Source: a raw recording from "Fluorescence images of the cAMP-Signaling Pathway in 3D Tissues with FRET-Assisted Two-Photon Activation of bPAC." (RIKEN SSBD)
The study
The authors fuse the light-activated adenylyl cyclase bPAC to mTFP1, a two-photon antenna meant to pass energy to bPAC by FRET (2pabPAC), to aim cAMP production at chosen cells in 3D tissue. PKA activity is read with the sensor Booster-PKA in MDCK cysts and mouse liver.

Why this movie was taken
It is one of several mouse liver recordings (hepatocytes, in vivo, inferred) comparing 2pabPAC, its Y72L mutant and no 2pabPAC. This one is a Y72L control; the mutation is inferred to disable mTFP1. Left: sensor brightness (grey). Right: same field, smoothed acceptor/donor ratio over the baseline median, shaded by brightness, blue 0.85 through cyan, green and yellow to red 1.45 or more; higher means more PKA activity. 17 frames: 5 baseline (0-121 s), black frame, 5 after local two-photon stimulation of 3 cells (209-329 s), black frame, 5 after whole-field one-photon light (596-717 s, mercury lamp inferred); about 30 s apart within runs. Light is inferred to fall in the unequal pauses; targets, doses and exact times are unknown. Two-photon imaging, 1040 nm; mean of 5 central planes 2 µm apart; 0.530 µm/pixel. No motion or bleaching correction, so the ratio may drift.

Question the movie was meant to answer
With the Y72L mutant, does PKA activity in the liver differ between baseline and the runs after each kind of light, and if so, where?

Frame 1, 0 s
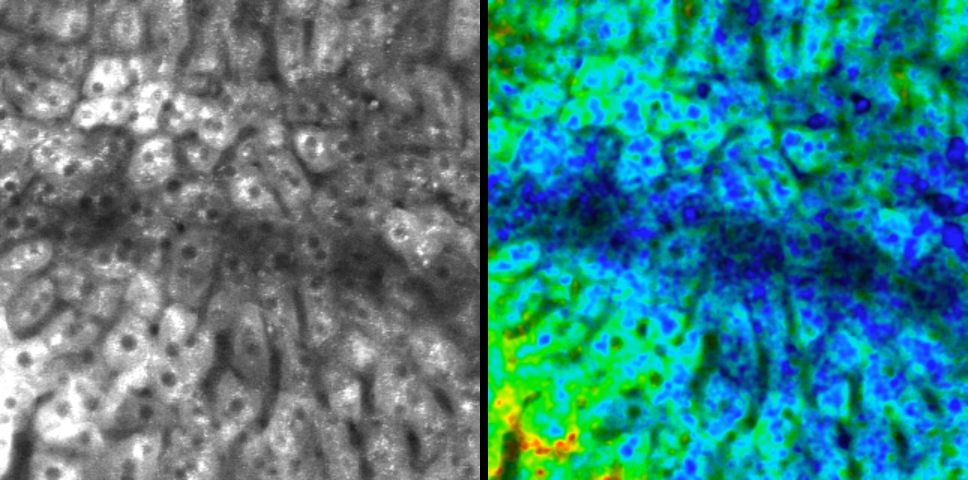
These are probably hepatocytes of a living mouse liver, packed in plates between sinusoids, the narrow blood channels seen as dark clefts. Their cytoplasm carries Booster-PKA and their nuclei, some apparently paired in one cell, stay dark, so the sensor seems largely excluded from them. Sensor level varies from cell to cell, and a dim band crosses the tissue, perhaps a vessel or poorly expressing cells.

In liver generally, glucagon or adrenaline drives adenylyl cyclase to make cAMP, which frees PKA's catalytic subunits to promote glycogen breakdown and glucose output; phosphodiesterases and phosphatases reverse this. Here bPAC would replace the hormone. Y72L presumably removes the mTFP1 chromophore, and thus the antenna, but should leave bPAC's own flavin photosensor intact. The prediction is little response in the three two-photon targets, but cAMP production under whole-field one-photon light.

No deliberate stimulus has yet been given. Because the ratio is scaled to the field's own baseline, typical cells read near 1 whatever their true PKA activity. Resting activity need not be low: in neurons, wild-type bPAC raises the Booster-PKA ratio even in the dark (PMC8522238). A patch of very bright cells at the lower left has the highest ratios. These could have higher basal PKA activity, but saturation or uneven detection could also raise the ratio, so each region is best compared with its own baseline.

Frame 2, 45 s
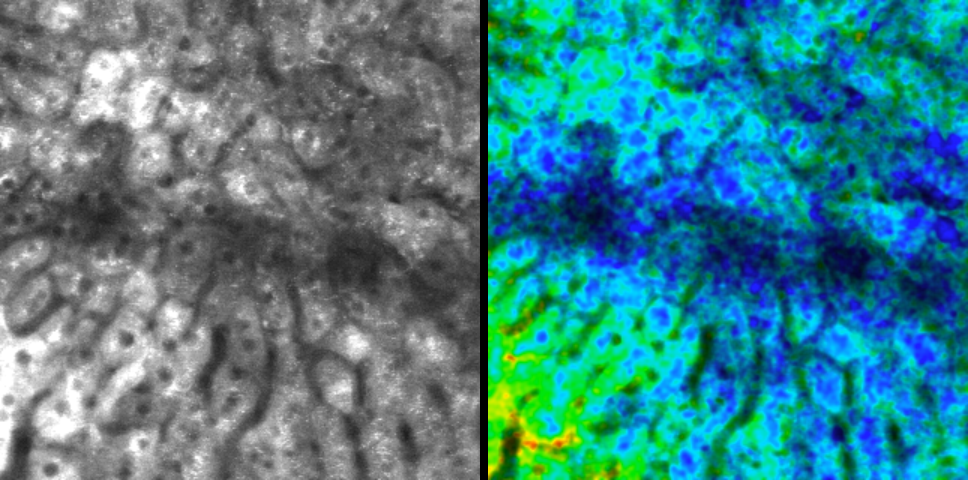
The hepatocytes stay at resting PKA activity, with no coordinated rise or fall in the Booster-PKA ratio, as expected before any deliberate light. The lower-left cells keep the highest ratios, so their difference from the rest is stable over this interval rather than a brief cAMP pulse. That persistence does not separate higher basal PKA activity from a detection artefact.

What did change is the slice of liver in view. In the upper half, several hepatocytes lose their crisp outlines and dark nuclei, while below the dim band the sinusoids become longer and more continuous. The sinusoids probably did not remodel this quickly; breathing or slow drift of the organ more likely carried the tissue through the focal plane. The patchy ratio shifts, mostly above and within the dim band, occur where different cells or parts of cells have moved into view, so they are not evidence of signalling. They show how much variation a real response must exceed.

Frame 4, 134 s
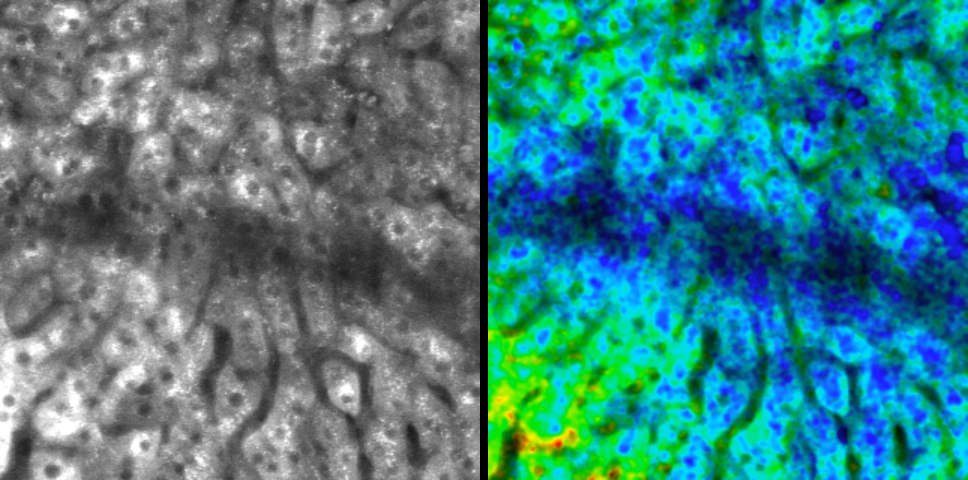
The hepatocytes remain at resting PKA activity. This is the fourth of five baseline frames (about 90 s at the stated pace, despite the 134 s label), so bPAC has had no deliberate light, and the absence of a coordinated rise is expected. The lower-left cells keep their high Booster-PKA ratios and the dim band stays low, so this regional pattern persists.

The liver itself moved and came back. Hepatocyte outlines and sinusoids blurred in the intervening frame, then sharpened, with the lower sinusoids back in nearly the same places and more dark nuclei visible above the band. Such quick reversal favours breathing or another transient displacement over the slow drift I offered earlier, and sinusoid remodelling is even less likely. Motion between the averaged planes probably caused the blur.

The smoother ratio pattern during the blur, and the patchier one now in the upper left, fit mixing of neighbouring cells rather than cAMP pulses. A later response should therefore persist within identifiable hepatocytes.

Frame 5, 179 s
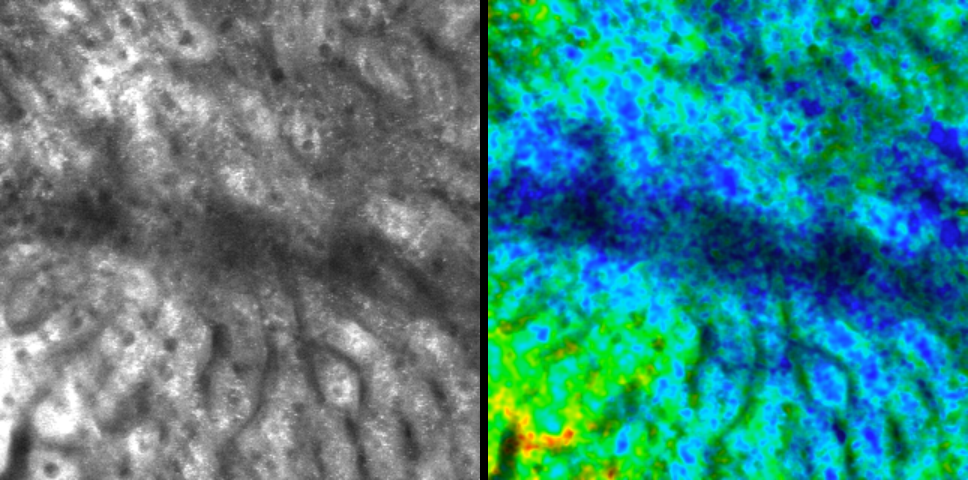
The hepatocytes end the baseline still near resting PKA activity, with no cell-confined rise that stands out from the background variation. This is the last pre-stimulus frame (about 121 s at the stated pace), so bPAC has still had no deliberate light.

The liver has shifted again. Above the dim band, cell outlines and dark nuclei blur, and some sinusoids below it narrow or fade. A second displacement after the recovery strengthens the case for breathing or another recurrent movement. The fine ratio changes in and above the band accompany this loss of cell structure, so they probably reflect mixing of cells and depths.

The lower-left hepatocytes are less easily dismissed: their higher Booster-PKA ratios now spread over more neighbouring cells, though several landmarks remain recognisable. A modest spontaneous rise in PKA activity is possible, but a new depth or uneven detection could produce the same spread. Either way, this region's baseline is less stable than I suggested, and a later rise here alone would be weak evidence for bPAC activation.

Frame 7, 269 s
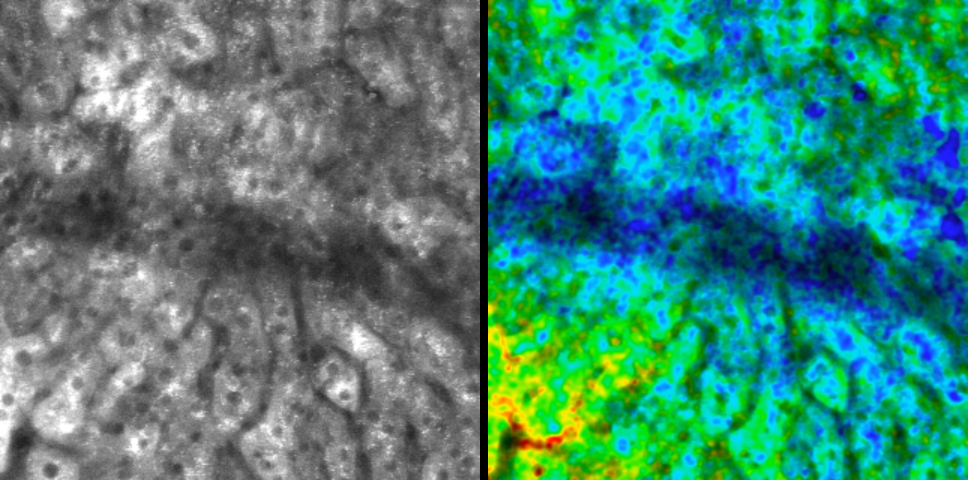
The hepatocytes show no response confined to three cells in this first frame after local two-photon stimulation (about 209 s at the stated pace). Near the middle of the field, where sister recordings with intact 2pabPAC show local rises of about 0.2 to 0.3 at this stage, the Booster-PKA ratio rises only about 0.03, no more than elsewhere. That fits the prediction that Y72L, lacking its mTFP1 antenna, delivers little two-photon energy to bPAC, although the targets here are unknown.

Instead the ratio rises slightly over most of the field, by about 4% in the median, above every baseline frame. The rise is largest at the lower left, already climbing at the end of baseline, and at the upper right; a recognisable hepatocyte enclosed by a forked sinusoid below the dim band also rises, from about 0.94 to 1.01. PKA activity may have increased diffusely, through hormonal input or weak cAMP production spreading through gap junctions, which couple hepatocytes in liver generally. A depth change or ratio drift remains at least as plausible, because two other Y72L recordings with steadier tissue show no such shift.

The tissue has moved again: hepatocyte outlines and nuclei sharpen on both sides of the band, and a rounded cell comes into view above it.

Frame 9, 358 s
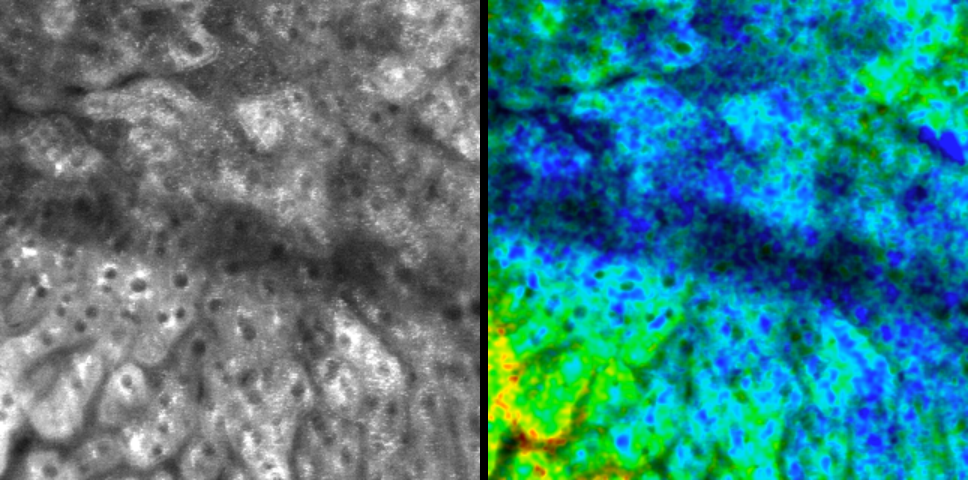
The hepatocytes still show no persistent rise in PKA activity confined to a few cells, now about a minute into the run after two-photon stimulation (the third frame, about 269 s at the stated pace). That agrees with Y72L being a poor two-photon activator, though motion could hide a weak response.

The slight field-wide rise lasted one more frame and is now gone, with the median Booster-PKA ratio back from about 1.01 to 0.97. The liver held roughly the same depth for that frame, then moved abruptly. Below the dim band, a different slice of hepatocytes appears, with many sharp dark nuclei, while the long sinusoids there disappear or are replaced. Above it, new clefts and cell outlines emerge. Because the ratio falls in the same step, particularly over the upper left, different cells in view explain it at least as well as PKA switching off.

The lower-left high-ratio region shrinks toward the edge, weakening my suggestion of a spreading, gap-junction-coupled rise. At the upper right the raised ratio now follows newly visible bright cells, but this is no new response: the area was already higher in the two preceding frames and is falling.

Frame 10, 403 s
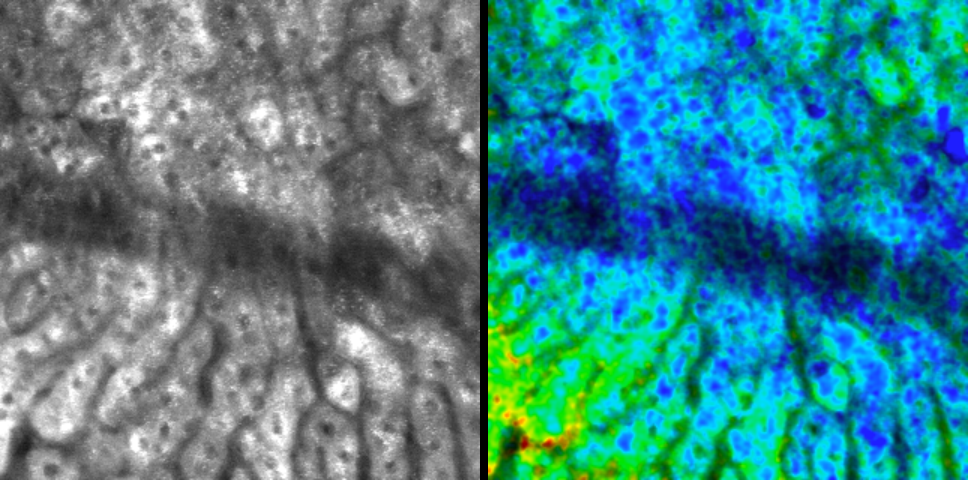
The hepatocytes still show no clear Y72L response to two-photon light, about 90 s into this run (fourth frame, about 299 s at the stated pace). The median Booster-PKA ratio stays at its baseline level. Below the dim band, the long sinusoids between hepatocyte plates are back, and many of the sharp nuclei seen in the last frame are gone. The liver has probably moved back toward its earlier depth, yet the slight field-wide rise does not return with it. It had therefore probably faded, though the match in depth is only partial.

The upper-right hepatocytes continue to fall toward baseline, leaving a raised ratio mainly around one rounded bright cell. That cell could have higher PKA activity, but it may equally be a brightness or depth effect. The lower-left hepatocytes keep their high ratios in much the same territory, without spreading further.

Above the band, the hepatocytes become brighter beside a dim area with a strikingly straight edge. That boundary does not follow cell outlines, so it probably reflects imaging or earlier light exposure rather than a difference in PKA activity.

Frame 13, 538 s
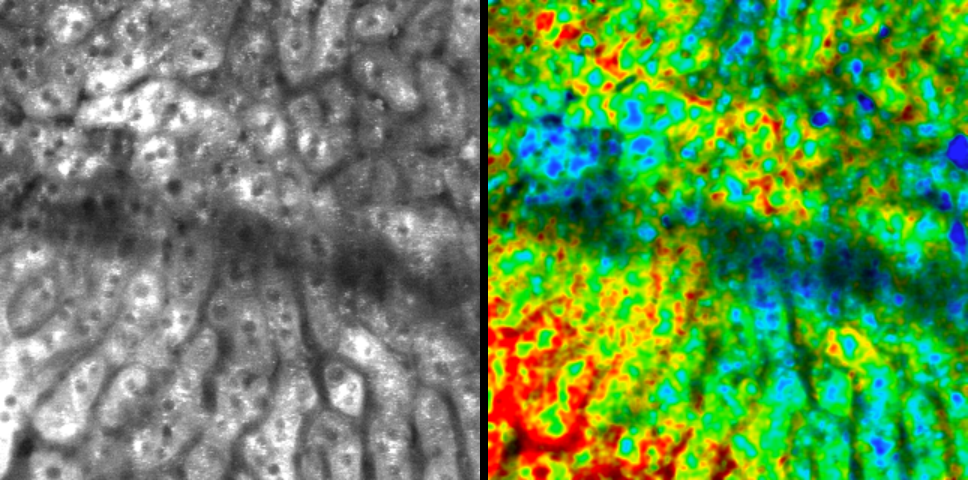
The hepatocytes now show a broad rise in Booster-PKA ratio, the median going from about 0.96 to 1.17, in this first frame after whole-field one-photon light (about 596 s at the stated pace). Blue light probably excited bPAC's own flavin, which Y72L should leave intact, so cells made cAMP and PKA phosphorylated the sensor. The ratio had stayed low through the end of the two-photon run, so the loss appears to lie in the antenna rather than the cyclase. Over four minutes went unimaged, hiding the rise's speed.

Above the dim band the depth has changed, sharpening nuclei and sinusoids. Below it, however, recognisable hepatocytes beside the same sinusoids have risen, so motion alone is unlikely. Donor bleaching by the lamp could also raise the ratio, but in a recording without 2pabPAC the same step is only about 0.04.

The response is uneven. The lower left reaches the highest ratios because it started high: relative to its own baseline it rises about 20%, like the cells above the band, although its top values reach the display limit. The lower right and the band itself rise about 16%. The straight-edged patch is the outlier, rising only about 5% despite bright cells, little more than without 2pabPAC. Earlier light exposure could have damaged its sensor or bPAC; uneven expression or lamp light could explain the rest.

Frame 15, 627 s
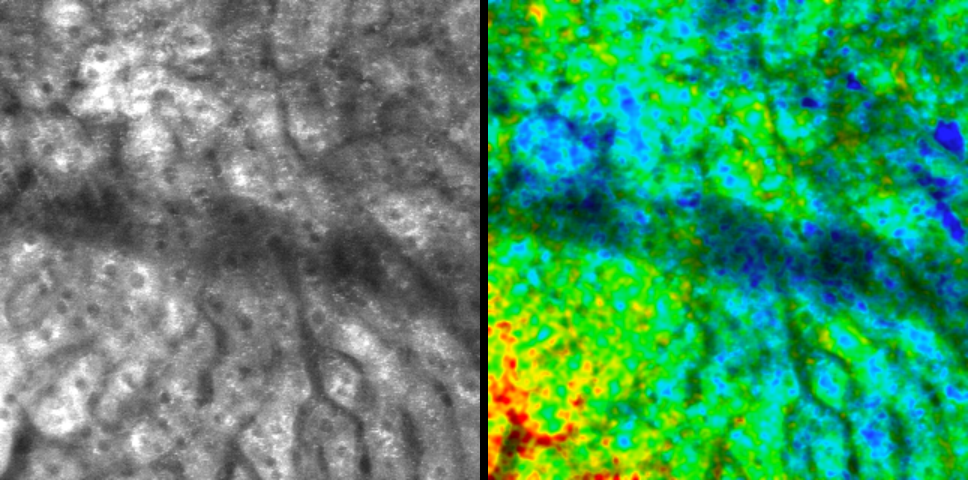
The hepatocytes are losing the raised PKA activity seen after whole-field light. Over roughly a minute (to about 656 s at the stated pace), the Booster-PKA ratio falls on both sides of the dim band. The fall begins while the same hepatocytes and sinusoids below the band are still recognisable, so motion is unlikely to explain all of it. The later step is less certain, because cells blur and a longer stretch of sinusoid comes into view.

In other work, bPAC's light-activated state relaxes within tens of seconds in the dark. Phosphodiesterases then probably clear the cAMP, and phosphatases dephosphorylate the sensor. This reversal weakens my earlier alternative of permanent donor bleaching, although reversible photoswitching of a sensor fluorophore could also fade.

The lower-left hepatocytes stay highest but retreat toward the edge, as in their earlier pattern. The patch near the straight boundary stays low throughout, so it adds no evidence of a response.

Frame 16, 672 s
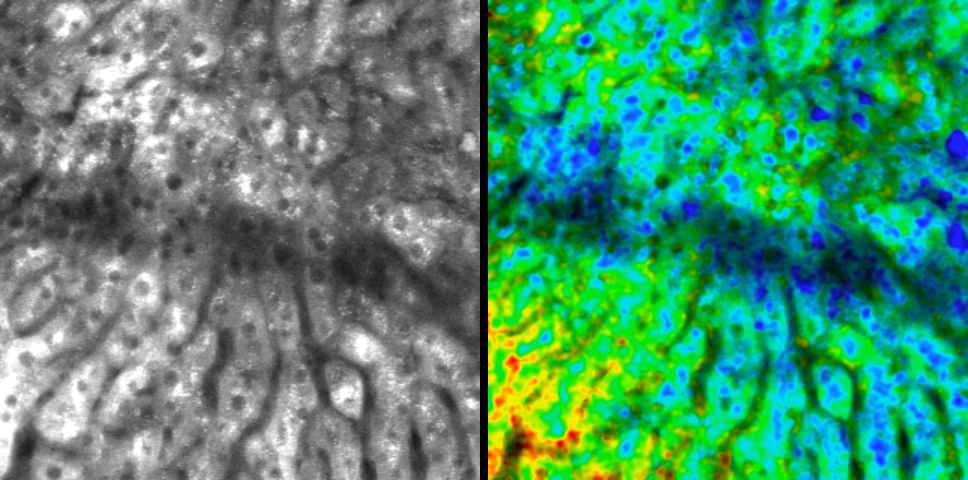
The hepatocytes' PKA activity is still declining after the whole-field response, but more slowly, in this fourth frame of the run (about 687 s at the stated pace). The median Booster-PKA ratio drops only from about 1.08 to 1.07, leaving a little under half of the original rise above baseline. The best test is below the dim band, where a bright hepatocyte enclosed by a forked sinusoid and its bright neighbour stay recognisable. Their ratios fall slightly, and each keeps about half of its rise. Clearance of cAMP and dephosphorylation of the sensor are therefore far from complete. In neurons, cAMP made by a membrane-anchored bPAC variant disappears within seconds whereas PKA activity takes about 10 minutes to return to baseline (PMC8522238), so slow dephosphorylation could account for the tail here. At the lower left, fewer cells reach the highest ratios, but that area still exceeds the rest.

The liver has moved again: sinusoids and nuclei sharpen on both sides of the band, and the patchier ratios follow this structure, so small local changes are not evidence of signalling.

In the two recognisable hepatocytes the bright interior has a lower ratio than the rim. Raised ratios also follow the dim sinusoids, so background or smoothing could produce those rims.

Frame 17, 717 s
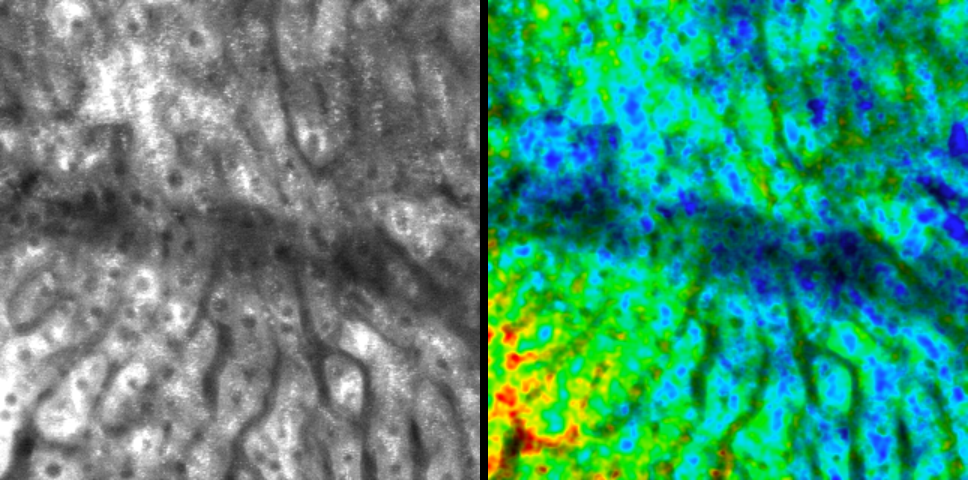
The hepatocytes end the recording with no second rise in PKA activity and with the whole-field response still fading. The median Booster-PKA ratio falls further, to about 1.04, leaving roughly a third of the rise above baseline. Below the dim band, the hepatocyte enclosed by the forked sinusoid holds its ratio while its bright neighbour falls from about 1.06 to 1.03, so neighbouring cells may be recovering at different rates. The lower-left hepatocytes still read highest.

Above the band ratios fall further, and a long sinusoid and different cell outlines appear there, so a new depth may contribute. The fall continues below the band and at the lower left too, however, and two other Y72L recordings decline over the same interval, so continued recovery is likely.

The low-ratio patch regains its right-angled edge. That edge shifts with the surrounding liver from frame to frame, so it belongs to the tissue rather than the scanner. It suggests a volume of liver altered by earlier scanning, perhaps through bleaching of the sensor or of bPAC, rather than naturally inactive cells.

Overall, Y72L shows no clear local two-photon response, but a broad, largely reversible one after one-photon light. A recording without 2pabPAC shows only a small, lasting step there, so most of the response probably depends on bPAC.

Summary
Booster-PKA reports PKA activity in what are probably hepatocytes, arranged in plates between sinusoids. bPAC should make cAMP when its flavin absorbs blue light. Y72L presumably removes the mTFP1 antenna that would let two-photon light do this, but leaves bPAC itself intact.

From 0 to about 121 s (label 179 s), the median ratio stayed at 0.97 to 0.98, with the highest values at the lower left. After two-photon stimulation (about 209 to 329 s), no rise confined to a few cells appeared; a slight field-wide rise of about 4% was present at about 209 and 239 s and gone by 269 s, when the liver also changed depth. At about 596 s (label 538 s), after whole-field one-photon light, the ratio was raised broadly, the median reaching 1.17. It fell throughout the run, quickly then more slowly, to 1.04 at 717 s, with about a third of the rise remaining. This fits cAMP production followed by incomplete clearance and sensor dephosphorylation. The dim band took part; the straight-edged patch barely did. The liver repeatedly moved through focus, perhaps with breathing.

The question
Largely yes for one-photon light, and no clear difference for two-photon light. After local two-photon light, two sister recordings with intact 2pabPAC show a rise of about 0.2 to 0.3 near the middle of the field; here the middle rises only 0.03, no more than the rest. The brief field-wide rise was largest at the lower left, where it began before stimulation, and at the upper right; two steadier Y72L recordings lack it, so depth change or drift is likely, but a weak diffuse response cannot be excluded. Unknown targets and motion could also hide a weak local one. After one-photon light, ratios rise about 20% above each region's own baseline at the lower left and above the band, about 16% at the lower right and in the band, and about 5% in the patch. The 538 s frame shows this best; 627 s against 179 s still shows it beside the forked sinusoid. A recording without 2pabPAC shows a step of only about 0.04 that hardly fades, so most of the rise probably needs bPAC, although a small lamp artefact may remain in the tail.

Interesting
1. The lower-left hepatocytes read highest in every run. All six recordings examined, including the one without 2pabPAC, have higher baseline ratios at the left side than at the right, so uneven detection probably contributes (moderate confidence), without excluding differences by position in the lobule. A uniform dye or a phosphorylation-dead sensor imaged in the same field would separate these.

2. The straight-edged patch above the band barely responds, yet its cells are bright. Its ratio was only slightly below that of the cells beside it at 0 s, but its brightness edge was already there and moves with the liver, making light exposure before the recording likely (moderate confidence). Applying forskolin would show whether its sensor still responds, and so whether bPAC was what was lost.

3. The dim band stays in almost the same place while cells change, and sinusoids below run toward it. Its cells respond nearly as well as those at the lower right, so it could be the shadow of an overlying vessel or tissue with less sensor around a vein. Confidence is low. A deep z-stack with intravascular dextran would distinguish them.

